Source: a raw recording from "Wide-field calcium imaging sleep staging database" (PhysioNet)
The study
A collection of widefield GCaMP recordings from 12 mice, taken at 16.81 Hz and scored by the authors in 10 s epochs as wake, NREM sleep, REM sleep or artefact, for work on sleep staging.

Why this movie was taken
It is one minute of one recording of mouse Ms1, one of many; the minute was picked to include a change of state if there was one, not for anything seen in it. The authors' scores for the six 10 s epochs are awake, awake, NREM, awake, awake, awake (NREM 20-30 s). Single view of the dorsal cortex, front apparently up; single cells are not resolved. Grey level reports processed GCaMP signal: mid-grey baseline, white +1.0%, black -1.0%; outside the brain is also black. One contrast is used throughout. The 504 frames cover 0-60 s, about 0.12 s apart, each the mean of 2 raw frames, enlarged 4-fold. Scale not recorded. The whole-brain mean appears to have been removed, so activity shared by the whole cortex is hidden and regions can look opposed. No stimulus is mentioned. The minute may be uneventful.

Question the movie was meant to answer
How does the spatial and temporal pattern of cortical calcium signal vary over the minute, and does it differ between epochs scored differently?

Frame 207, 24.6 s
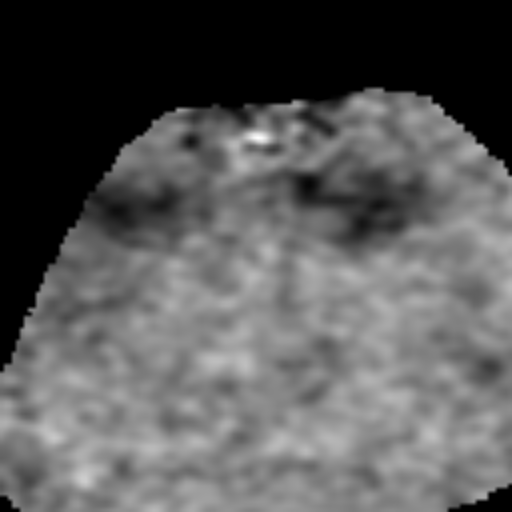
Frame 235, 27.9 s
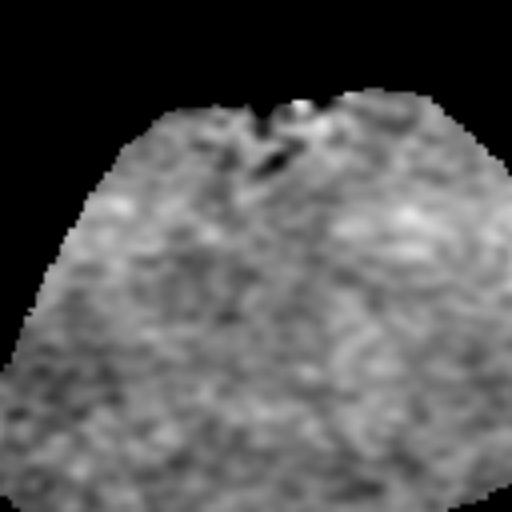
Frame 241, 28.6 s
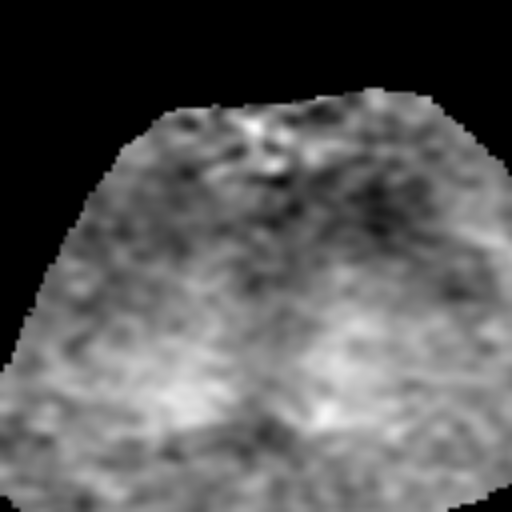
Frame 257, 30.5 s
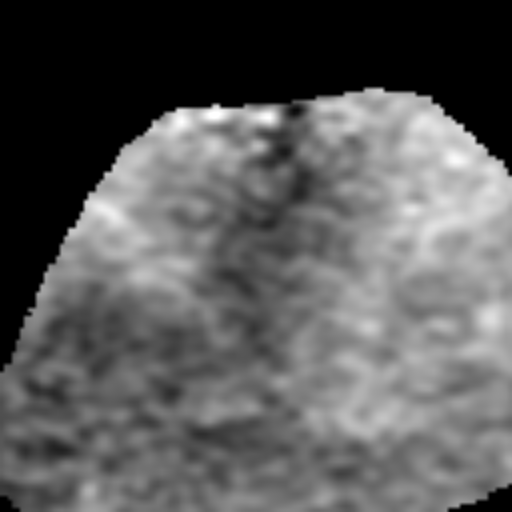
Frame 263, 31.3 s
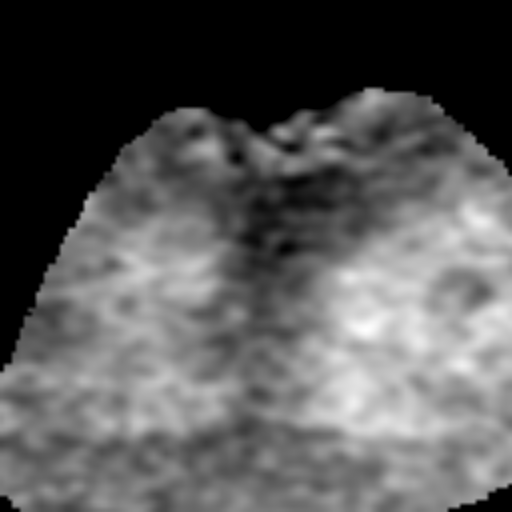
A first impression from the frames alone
A posterior-high state of about 17 s starts inside the NREM epoch and is strongest in the next wake-scored epoch. Seen: frontal cortex is mostly above posterior cortex until about 23.5 s, then mostly below it until about 41 s. The opposition is greatest at 39.1-39.2 s. From the earlier analysis in my summary, its mean map resembles a REM map from another recording of this mouse (spatial correlation about 0.8). Other work, cited in the notes, associates posterior-high waking patterns with drowsiness. Inference: one continuous low-arousal or intermediate state that 10 s scoring divides into NREM and wake. Mean removal makes front and back look more opposed, and any smooth gradient map would correlate to some degree.

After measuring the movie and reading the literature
Back-of-cortex activity outlasts a brief sleep score
In one minute from one mouse, the back of the cortex stays relatively brighter than the front for about 18 seconds, starting inside a 10-second block scored as sleep and running through a whole block scored as awake; similar patterns are already known from REM sleep, non-REM sleep and drowsy waking, and without brain-wave or muscle recordings the movie cannot say which state the mouse was in.

What is missing comes first: the record holds no EEG, EMG, pupil, video or unremoved mean, so whether the mouse was alert, drowsy or asleep is untested.

What is seen, in one minute of one mouse, is a swing along one cortical axis. Frontal-motor cortex is relatively bright until about 24 s, then relatively dark against parietal and probable visual cortex until 41-42 s. The front-minus-back difference goes from +0.33% to -0.50%, flips within about 2 s and reaches -1.40% at 39.2 s. Both hemispheres take part, the right more, and four of four region placements give a run of 18.2-18.7 s. The first reader's description is right.

Processing is unlikely to have produced it. Averaging two frames cannot, and centring the excerpt leaves the run unchanged. Subtracting a common mean cannot alter front-minus-back, though pixel-wise regression could, and I cannot tell which was used. Fine vessel-like structure on the right follows the swing, so a vascular share is possible.

The pattern is not peculiar to this moment. Its map matches this mouse's REM map at 0.84, or 0.52 without a simple gradient. REM-like events appear in 3 of 3 other recordings of this mouse, including an all-wake minute. By sign alone, a shallow 16.9 s run lies wholly in scored wake in fc3. The main event stands out by depth: lowest 17 s mean -0.52, against -0.11 and -0.18, and in 0 of 2,000 surrogates built on either other recording's spectrum. Surrogates from its own spectrum reach it 8-9% of the time. It is also a chain of surges of differing shape, so 'one continuous state' exceeds the data.

Nor does NREM scoring predict it: 0 of 6 NREM epochs in three movies are clearly posterior-high. Two of three sleep-to-wake boundaries are followed by over 10 s of it, both in Ms1; Ms10 goes the other way. Slow fluctuation rises slightly, but that measure misses scored NREM in fc3.

Low arousal is still the likeliest single cause, at about 45%, because Wang et al. (PMC9653484), with EEG and EMG, describe the same axis: medial-occipital 'REM-like' maps dominate REM, alternate with sensorimotor maps in NREM and appear in drowsy wake. A mouse that merely stops moving is nearly as likely (35%). What remains new is a single run crossing a scored boundary. The useful test is whether frontal cortex regularly re-engages more than 10 s after scored awakening, using EEG, EMG and the mean restored.

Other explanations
1. Ordinary waking fluctuation, such as the end of movement that had raised frontal cortex at 10-23.5 s (about 35%). For: same map in all-wake fc5; 16.9 s same-sign run in scored wake in fc3; run length expected from this movie's spectrum; facial movement raises motor and somatosensory signal in PMC9653484. Against: depth is 0 of 2,000 under fc5's or fc3's spectrum. Untested: no movement record.

2. Product of processing (about 8%). Projection: single-view widefield, no depth projection. Averaging two frames cannot make an 18 s swing. Excerpting: the minute was chosen to hold a change of state, and its zero comes from the recording, but centring leaves the run unchanged. Mean removal: subtracting one common value cannot change front-minus-back; regression with pixel-specific weights could. I could not tell which was used. The residual mean is small (SD 0.012%) but correlates with FB at 0.73, so removal is not clean. Whether the front fell or the back rose is lost.

3. Motion, vessel or haemodynamic artefact (about 8%). Frontal vessel sharpness has no step and r = 0.04 with FB. Against me: cortical high-pass SD has r = 0.32, the sinus row -0.33, and the first fine-scale component -0.83 with vessel-like streaks on the right. A partial vascular share is likely.

4. REM intrusion (under 5%). About half the REM depth; planar-removed r only 0.52; REM straight from wake is not expected (established knowledge).

Not exclusive of these: scores offset from imaging (about 10%). Posterior-high outlasts scored sleep by about 11-12 s here and 14 s in fc8, but fc8's large bursts begin about 32-33 s, near its scored awakening.

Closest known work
Nearest: PMC9653484 (Wang et al. 2022; opened).
- Same: mesoscale GCaMP in mice, global signal removed by regression, anterior-posterior axis. REM-like maps (medial/occipital high, sensorimotor low) alternate with REM-opponent maps in NREM (1:1.1); wake is mostly REM-opponent (1:3.2), except drowsy states with constricted pupil and no facial movement. More REM-like events precede microarousals and more REM-opponent events occur during them. The text says Fig. 5 and Supplementary Figs 15-17 plot this; not seen.
- Differs: has EEG, EMG and pupil.
- Left as new: one run crossing an NREM-to-wake score boundary and lasting about 11-12 s into scored wake, which the passages I read do not describe. That is one event. It also runs against their finding of REM-opponent activity during microarousals, if the scored waking is a true arousal.

PMC13474266 (opened). Same: fixed epochs hide intermediate mouse vigilance states. Differs: EEG/EMG only; transitions average about 2-4 s.

PMC5883328 (opened). Same: dorsal areas move oppositely with locomotion. Differs: voltage imaging in wake; axis is limb-motor and auditory versus barrel/LM.

PMC7758068 (search result only, not opened): head-fixed mice often fall asleep during imaging.

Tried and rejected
- My first draft said a run over 10 s outside REM or its aftermath occurs only in the main movie. That holds only for framewise REM-map correlation above 0.4; by FB sign, fc3 has 16.9 s in wake and fc5 up to 12.1 s. Claim narrowed, probabilities lowered.
- Run length as evidence of a distinct state: rejected.
- 0.5-4 Hz fluctuation as a sleep marker: fails to separate NREM from wake in fc3.
- Whole-map correlation as evidence of REM: 0.84 falls to 0.52 without a plane.
- NREM as the cause of posterior-high: 0 of 6 NREM epochs below -0.1 raw; not supported as a rule.
- Repeated frames: no duplicate pairs; odd and even frame steps differ equally, so about 504, not 252, frames are distinct.
- Saturation: 0.2% of pixel values.
- Bounding the mean-removal effect from the residual mean (last lines): not informative, a uniform residual cannot alter FB.
- Papers from the source lab: not found in the open collection.

